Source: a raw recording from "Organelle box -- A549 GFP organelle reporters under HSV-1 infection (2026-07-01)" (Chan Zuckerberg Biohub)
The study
Live A549 human lung adenocarcinoma cells, each well carrying one GFP-tagged organelle marker, are left uninfected or infected with mCherry-tagged herpes simplex virus 1 at MOI 3 and imaged on a spinning-disk confocal. The collection pairs organelle reporters with label-free phase, a nuclear stain and a virus signal.

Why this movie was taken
It is one field of well A3, the uninfected control for the SLC3A2 marker (9 control fields; 16 infected fields in well B3). Top left: GFP-tagged SLC3A2, a plasma membrane marker, as a maximum projection that may not span the cells' whole depth. Top right: phase reconstructed from brightfield, one plane. Bottom left: viral mCherry, which fills infected cells, one plane; no virus was added here. Bottom right: Hoechst (DNA), one plane. Seven frames, at 0, 3, 6, 9, 12, 15 and 18 h after virus was added to the infected wells; 0.351 µm per pixel. Cells can move, divide or detach unseen between frames. Fluorescence is shown at gamma 0.7 with fixed contrast, and the brightest parts can saturate. Bleaching, drift and focus are not corrected. Fields of one well may overlap and are not independent replicates. The field was not chosen for any event.

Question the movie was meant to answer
Without virus, what do the membrane marker, cell shape, cell number and nuclei do over 18 h, as a baseline for the infected wells?

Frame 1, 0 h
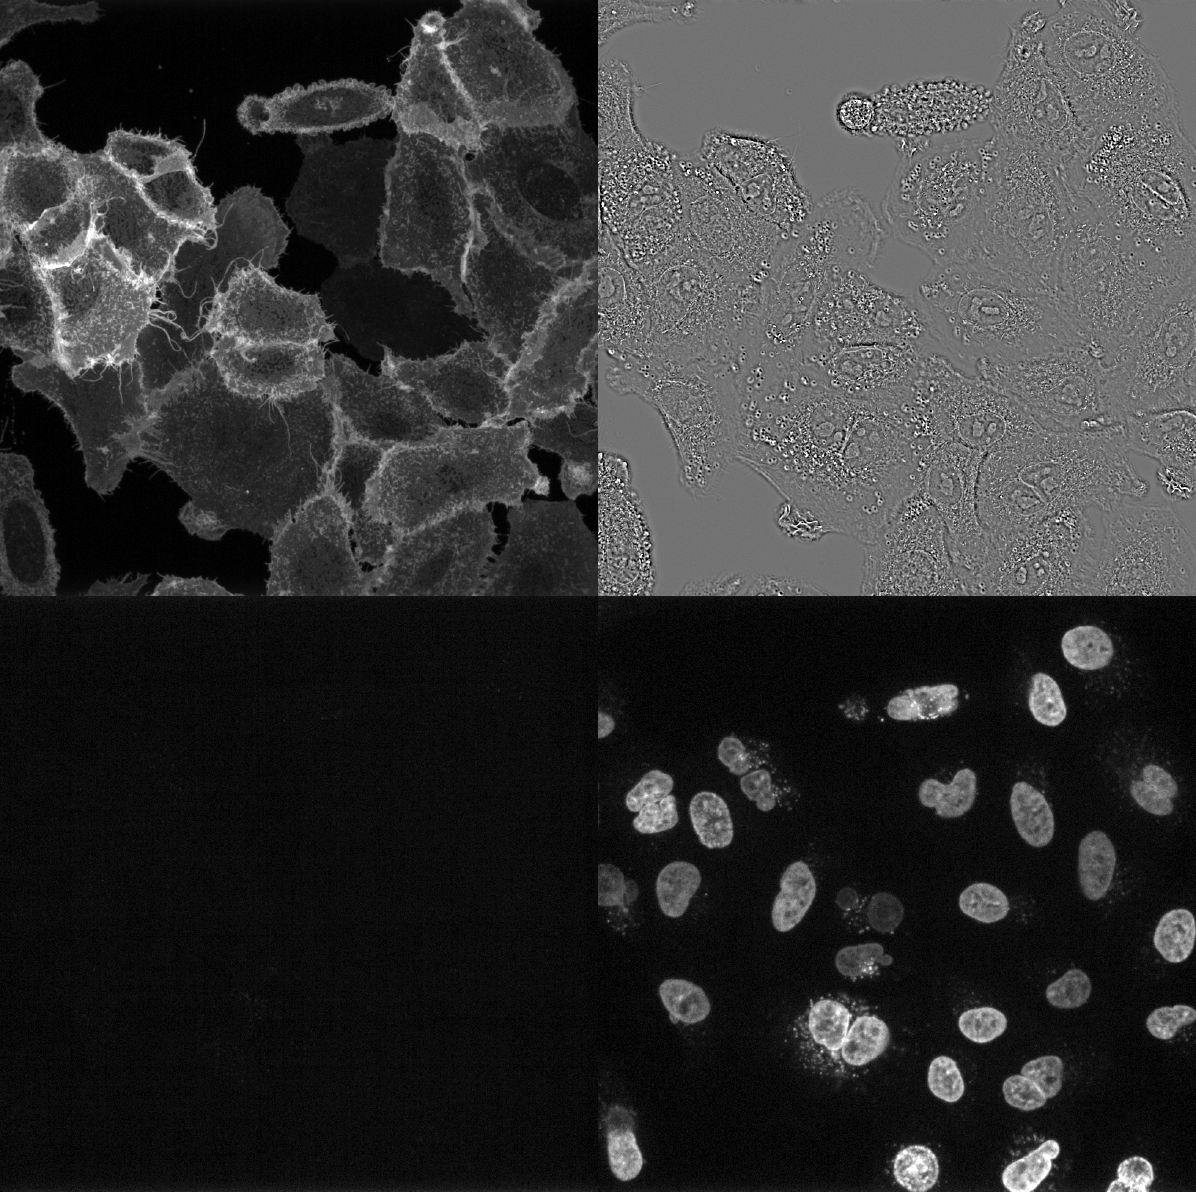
These A549 lung carcinoma cells form a patchy, subconfluent epithelial sheet, attached to neighbours in some places and facing open substrate in others. GFP marks SLC3A2 (CD98 heavy chain), known from other work to carry amino acid transporters such as LAT1 and xCT to the plasma membrane and to interact with integrins [PMC10562705]. HSV-1 can remodel membranes, round cells up and reorganise nuclei, so this virus-free well tests what the cells do on their own. The empty mCherry channel fits that.

At 0 h most cells are spread and adherent. SLC3A2 outlines them, strongest at cell–cell borders, where stacked or folded membrane adds up in projection, and along fine filopodia or retraction fibres at free edges. Its level varies widely between neighbours, probably from uneven reporter expression, with cell thickness contributing.

Most nuclei are smooth ovals with dark nucleoli, and none shows a clear mitotic figure, although one at the lower edge is round, very bright and clumped along its rim, possibly approaching mitosis. The baseline is not uniform, though: several nuclei are lobed, and one very large, flat cell and at least one smaller cell each hold two apposed nuclei, suggesting failed cytokinesis or fusion. Hoechst puncta beside many nuclei are probably dye held in lysosomes or other vesicles. A narrow, granular cell with a rounded protrusion and a beaded, blebbed-looking margin looks stressed, before any virus could be blamed.

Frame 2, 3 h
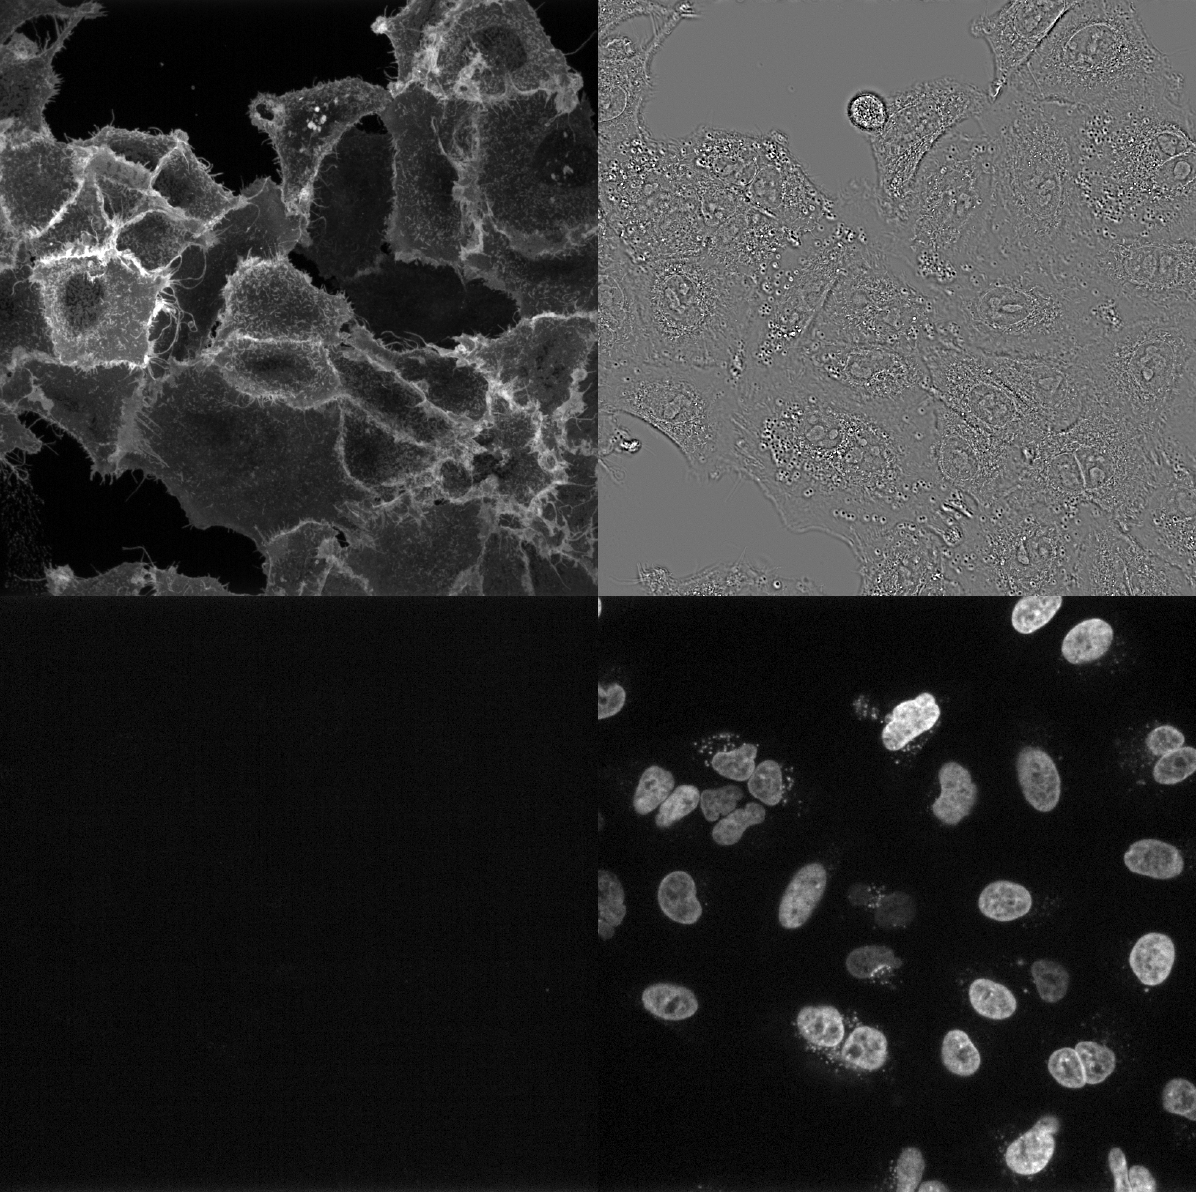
The uninfected sheet is remodelling itself: cells migrate, spread and exchange neighbours while SLC3A2 stays at borders and filopodia, and the mCherry channel remains empty. The narrow granular cell has spread into a broad triangle, so its earlier stressed appearance was at least partly reversible. It still carries a rounded, vesicle-rich body with Hoechst puncta but no visible nucleus, and now shows bright internal SLC3A2 spots, possibly endosomes.

Two cells have probably divided unseen. In the left-hand cluster, one oval nucleus with clumped chromatin has given way to two smaller, dimmer nuclei in the same place, and SLC3A2 outlines smaller cells there, though nuclear crowding could mimic this. At the lower edge, the round, very bright nucleus has been replaced by two nuclei about half as bright, partly cut off by the edge, with a new SLC3A2-positive border at the site. Both parents were probably in late G2 or early prophase at 0 h. The large cell remains flat and binucleate.

A thick cell at the lower left edge is gone, leaving faint SLC3A2-positive specks across its whole former footprint. Similar specks already trailed behind it at 0 h, so it more likely crawled out of view, shedding membrane from its retraction fibres, than died in place, though detachment is not excluded.

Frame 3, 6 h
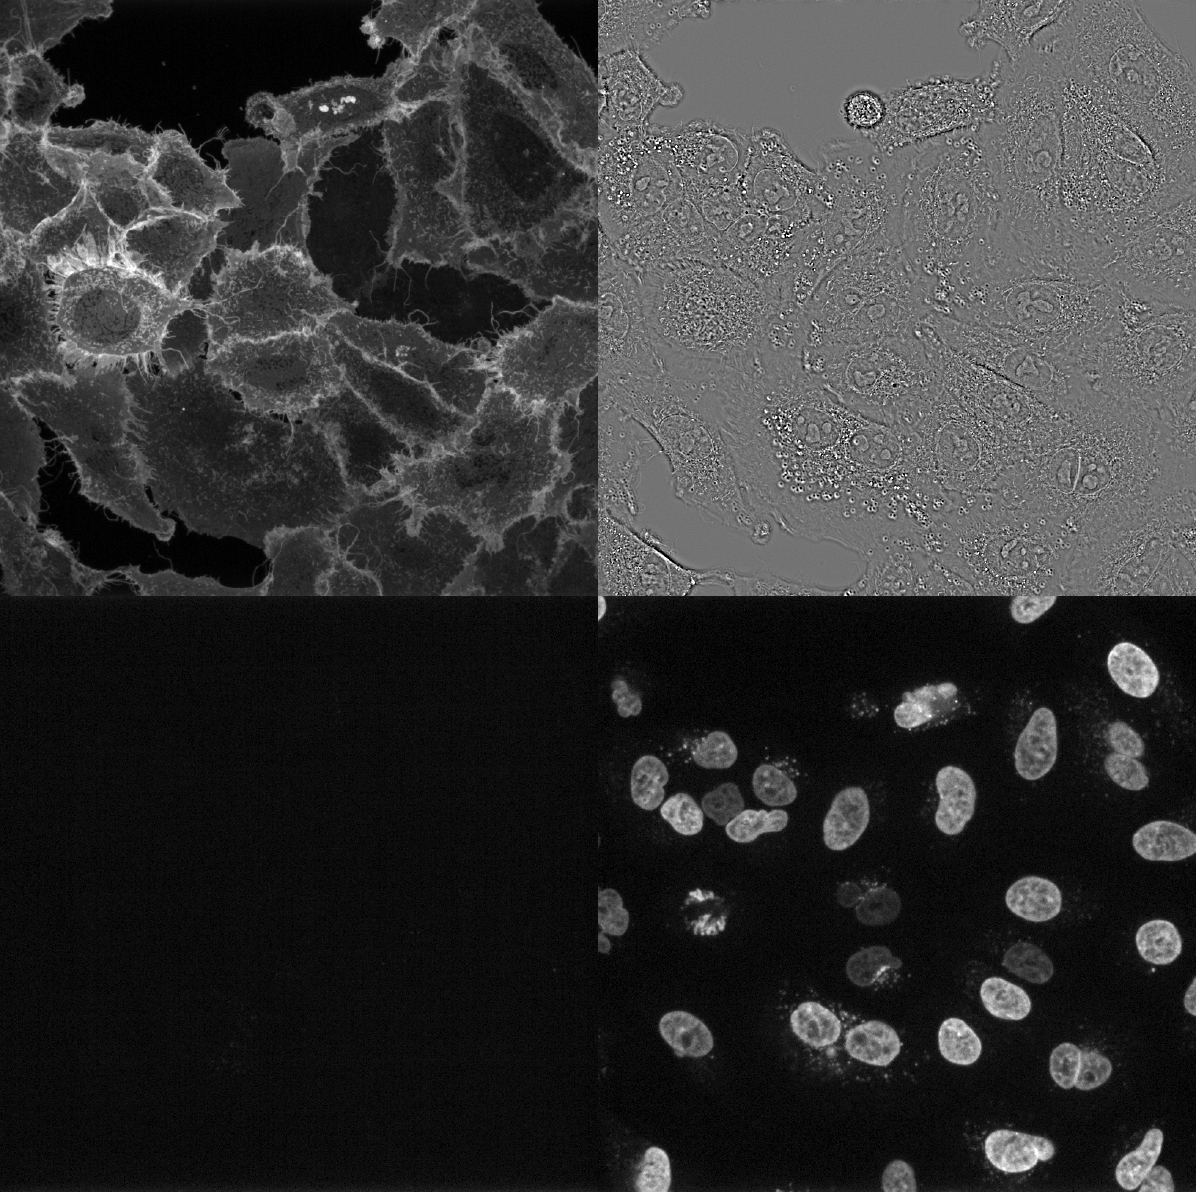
A cell below the left-hand cluster has entered mitosis, the first unmistakable mitotic figure here and direct evidence that the virus-free cells are cycling. Its intact nucleus has become a broken, hollow ring of separate condensed chromosomes, two facing arcs with sparse chromatin between, and phase no longer shows a nuclear outline or nucleoli. This is most likely prometaphase seen nearly end-on, though one optical plane cannot exclude early anaphase. SLC3A2 shows the cell drawn in to a smooth oval, with radial retraction fibres probably holding it to its old footprint, but phase shows no bright rim around it, so it has rounded only partly and stays fairly flat. Chromatin reorganisation and cell retraction thus occur here without virus.

The granular cell's recovery did not last. It has contracted back into a narrow shape, its internal SLC3A2 spots are larger, and its nucleus is unevenly lobed. That suggests continuing stress with membrane protein held in endosomes or lysosomes, but not yet death.

Elsewhere, the dim cell beside it has carried its elongated nucleus roughly 30 µm toward open substrate, and cells have closed about half of the lower-left gap, one trailing a narrow tail. The large cell stays binucleate; mCherry remains empty.

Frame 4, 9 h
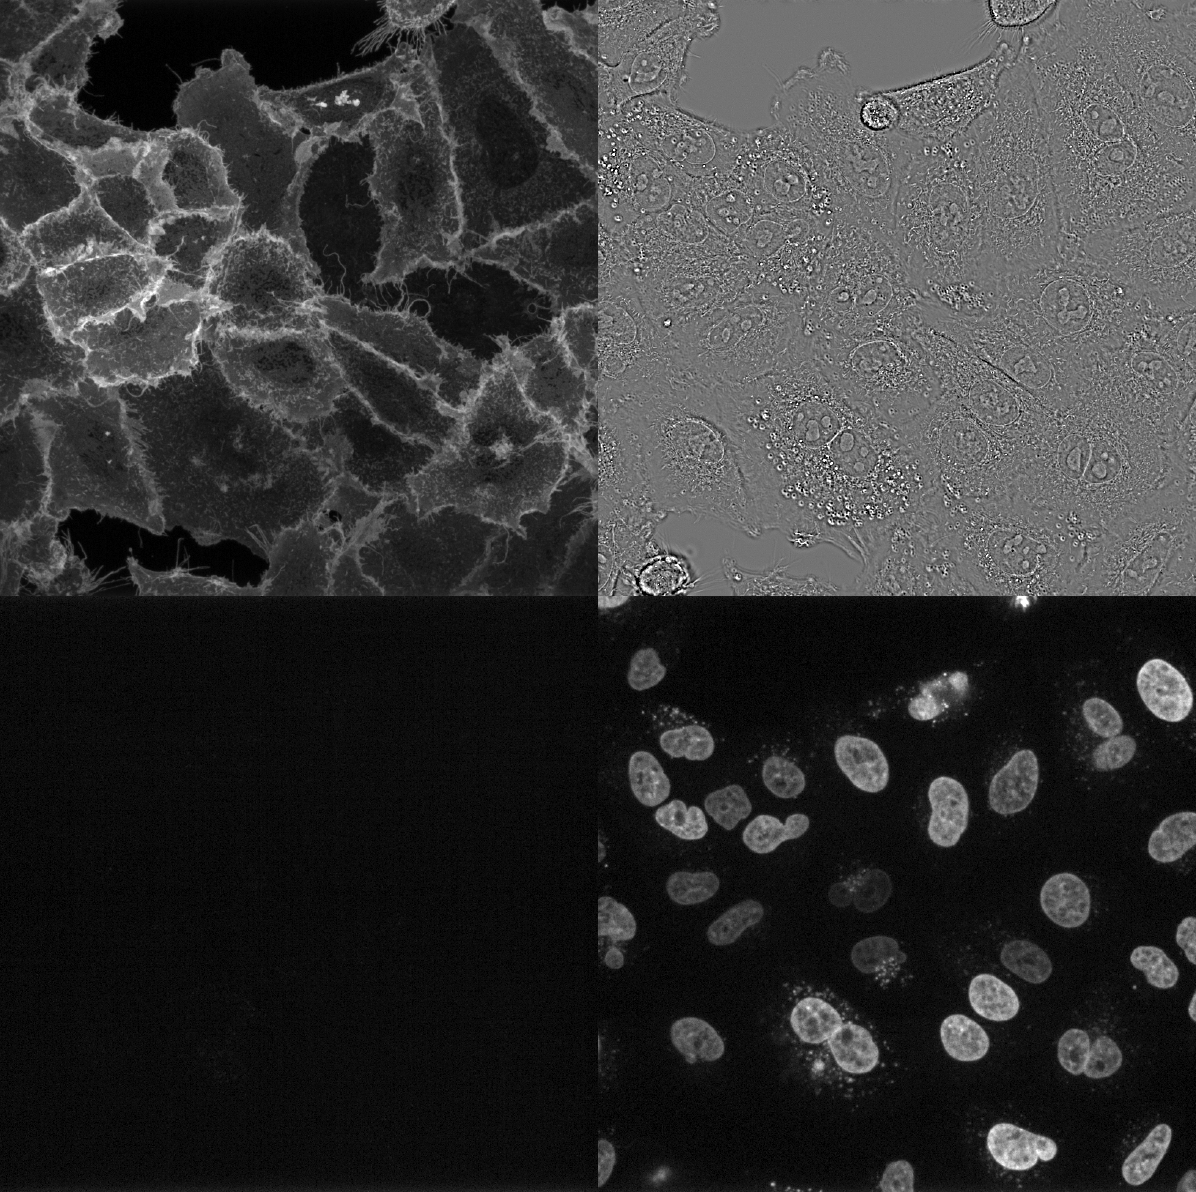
The dividing cell has completed mitosis within 3 h without virus. Two dim interphase nuclei with re-formed nucleoli lie where its condensed chromosomes were. Its daughters are spread, and SLC3A2 marks a bright border between them, so its retraction was transient and reversible. This strengthens the earlier inference of an unseen division in the cluster above. At the right edge, a round, bright nucleus has been replaced by a smaller, dimmer one beside another at the edge, with a new SLC3A2 border between them, so a further division is likely.

Two cells at the field edges have now rounded. The upper one, on radial retraction fibres, has very bright, compact DNA, suggesting mitosis, though the edge cuts it off. The lower-left one has only blurred DNA in this plane, so mitosis and detachment both remain possible.

The dim migrating cell has pushed a broad lamella into open substrate, its nucleus following by about 20 µm, and spreading neighbours have shrunk the lower-left gap. The granular cell has stretched into a concave-edged shape, keeping its internal SLC3A2 spots and lobed nucleus, so its stress persists without collapse. The large cell's two nuclei are back in contact, as at 0 h, after standing apart at 6 h, so they shift within one shared cytoplasm. mCherry stays empty.

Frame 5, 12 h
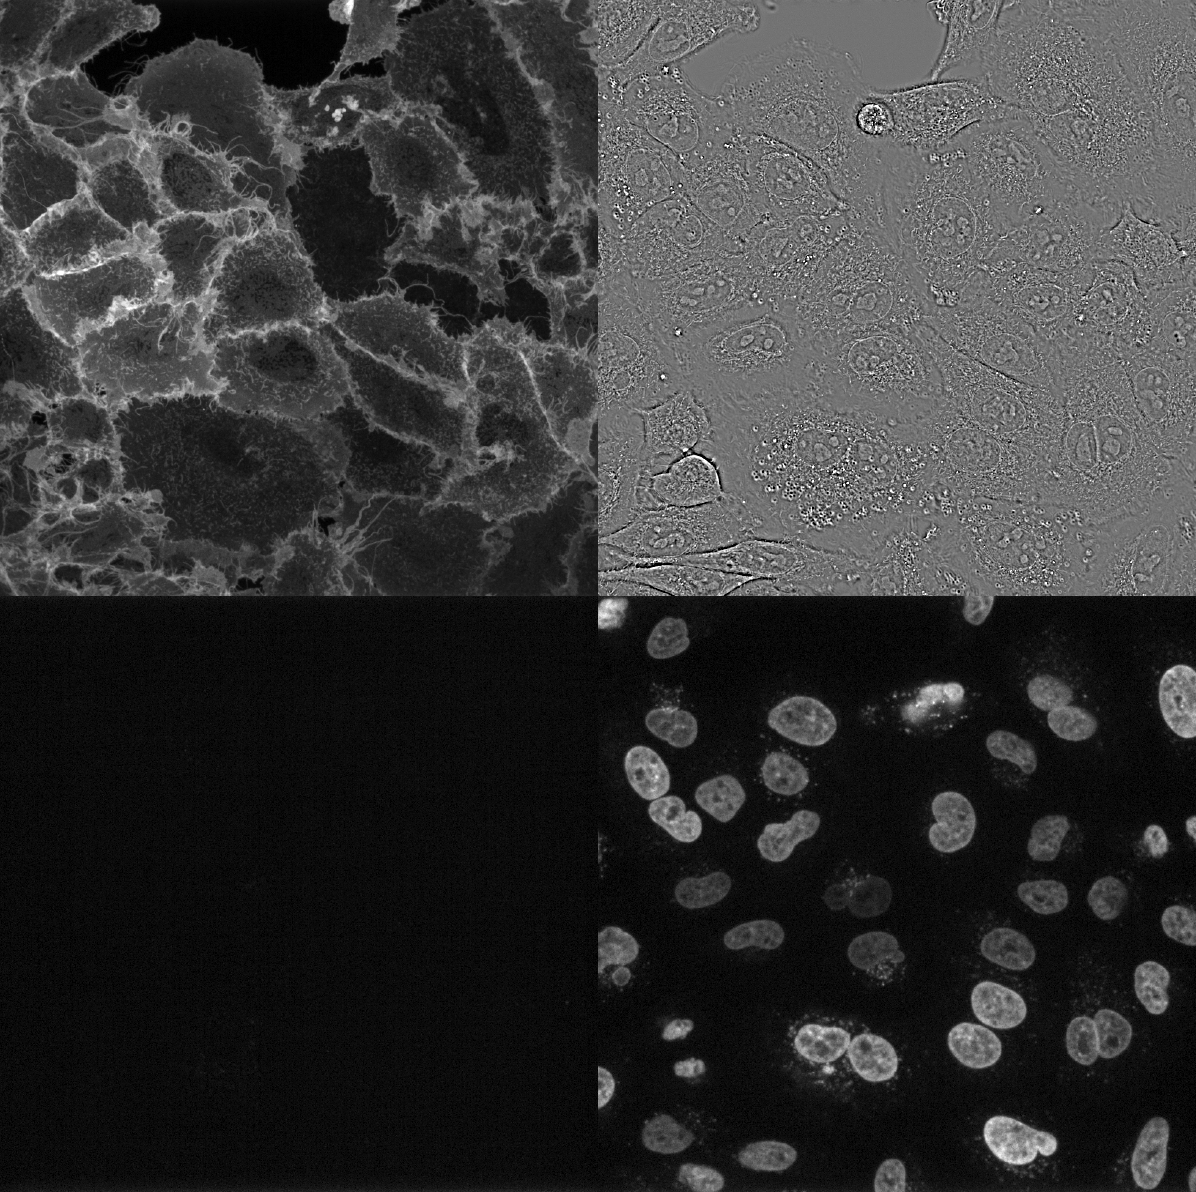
The uninfected cells go through a burst of division. Near the lower-left gap, a flat cell with one oval nucleus has become two small neighbours, each with compact, bright DNA. This is probably telophase or just after cytokinesis, before the chromatin has decondensed.

On the right, two larger, brighter nuclei appear to have given way to pairs of smaller, dimmer ones, as expected when DNA is shared between daughters; each new nucleus has a little under half its predecessor's Hoechst signal. One pair lies in SLC3A2-poor cells, like the probable parent, suggesting reporter level is inherited. At the right edge, one oval nucleus has been replaced by a compact nucleus in a contracted cell, with a second nucleus beside it cut off by the edge, probably another late division.

The upper rounded cell's site now holds a spread cell with an interphase nucleus, fitting mitotic exit. Elongated cells now largely cover the lower-left gap, but the rounded cell's fate there is untraceable.

The dim migrating cell has fanned out, its nucleus advancing about 25 µm. The granular cell keeps its internal SLC3A2 spots and lobed nucleus, and mCherry stays empty.

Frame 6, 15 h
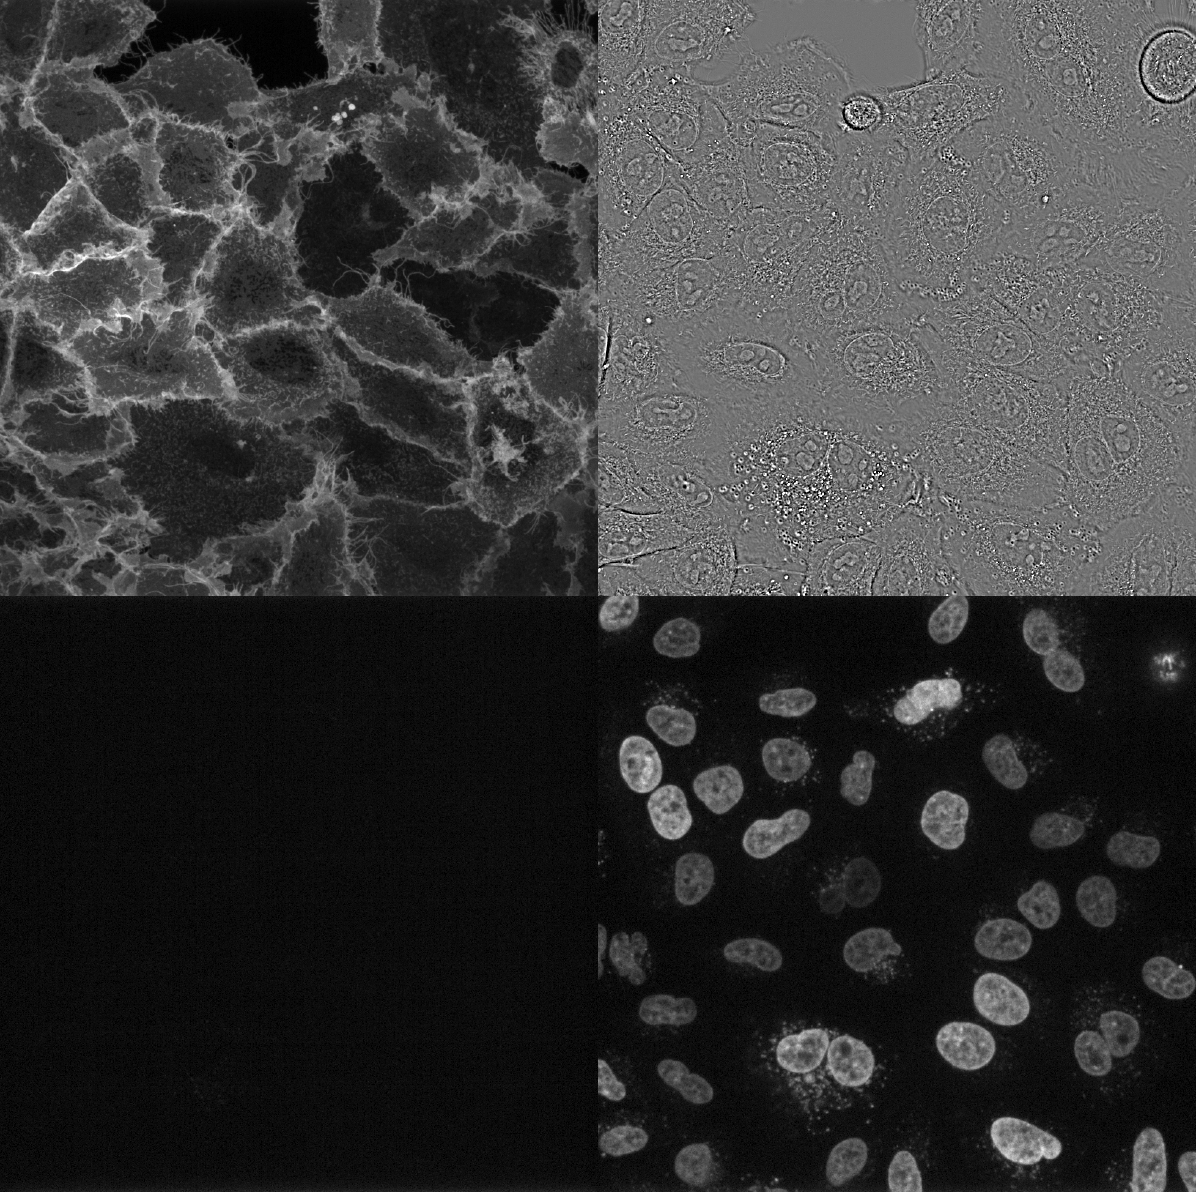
The uninfected cells keep dividing while earlier daughters return to interphase. At the upper right edge, a cell with a large, bright nucleus has rounded up, its DNA now short condensed bodies. A smooth outline without blebs and SLC3A2-positive radial retraction fibres favour mitosis, probably prometaphase, over apoptosis, though one plane cannot settle the stage.

The migrating cell has probably divided unseen: its large nucleus has given way to two smaller, dimmer ones about 36 µm apart, one near the leading edge and one behind, each with a little under half the parent's Hoechst signal and no other nearby source for the second. Migration and division thus seem to alternate here.

The compact pair at lower left has decondensed into larger nuclei in flattened cells, supporting telophase at 12 h. The contracted right-edge cell has also spread around an interphase nucleus, and the lower-left gap has closed.

The granular cell has flattened, with fewer internal SLC3A2 spots, suggesting partial recovery, but its nucleus stays lobed. mCherry remains empty.

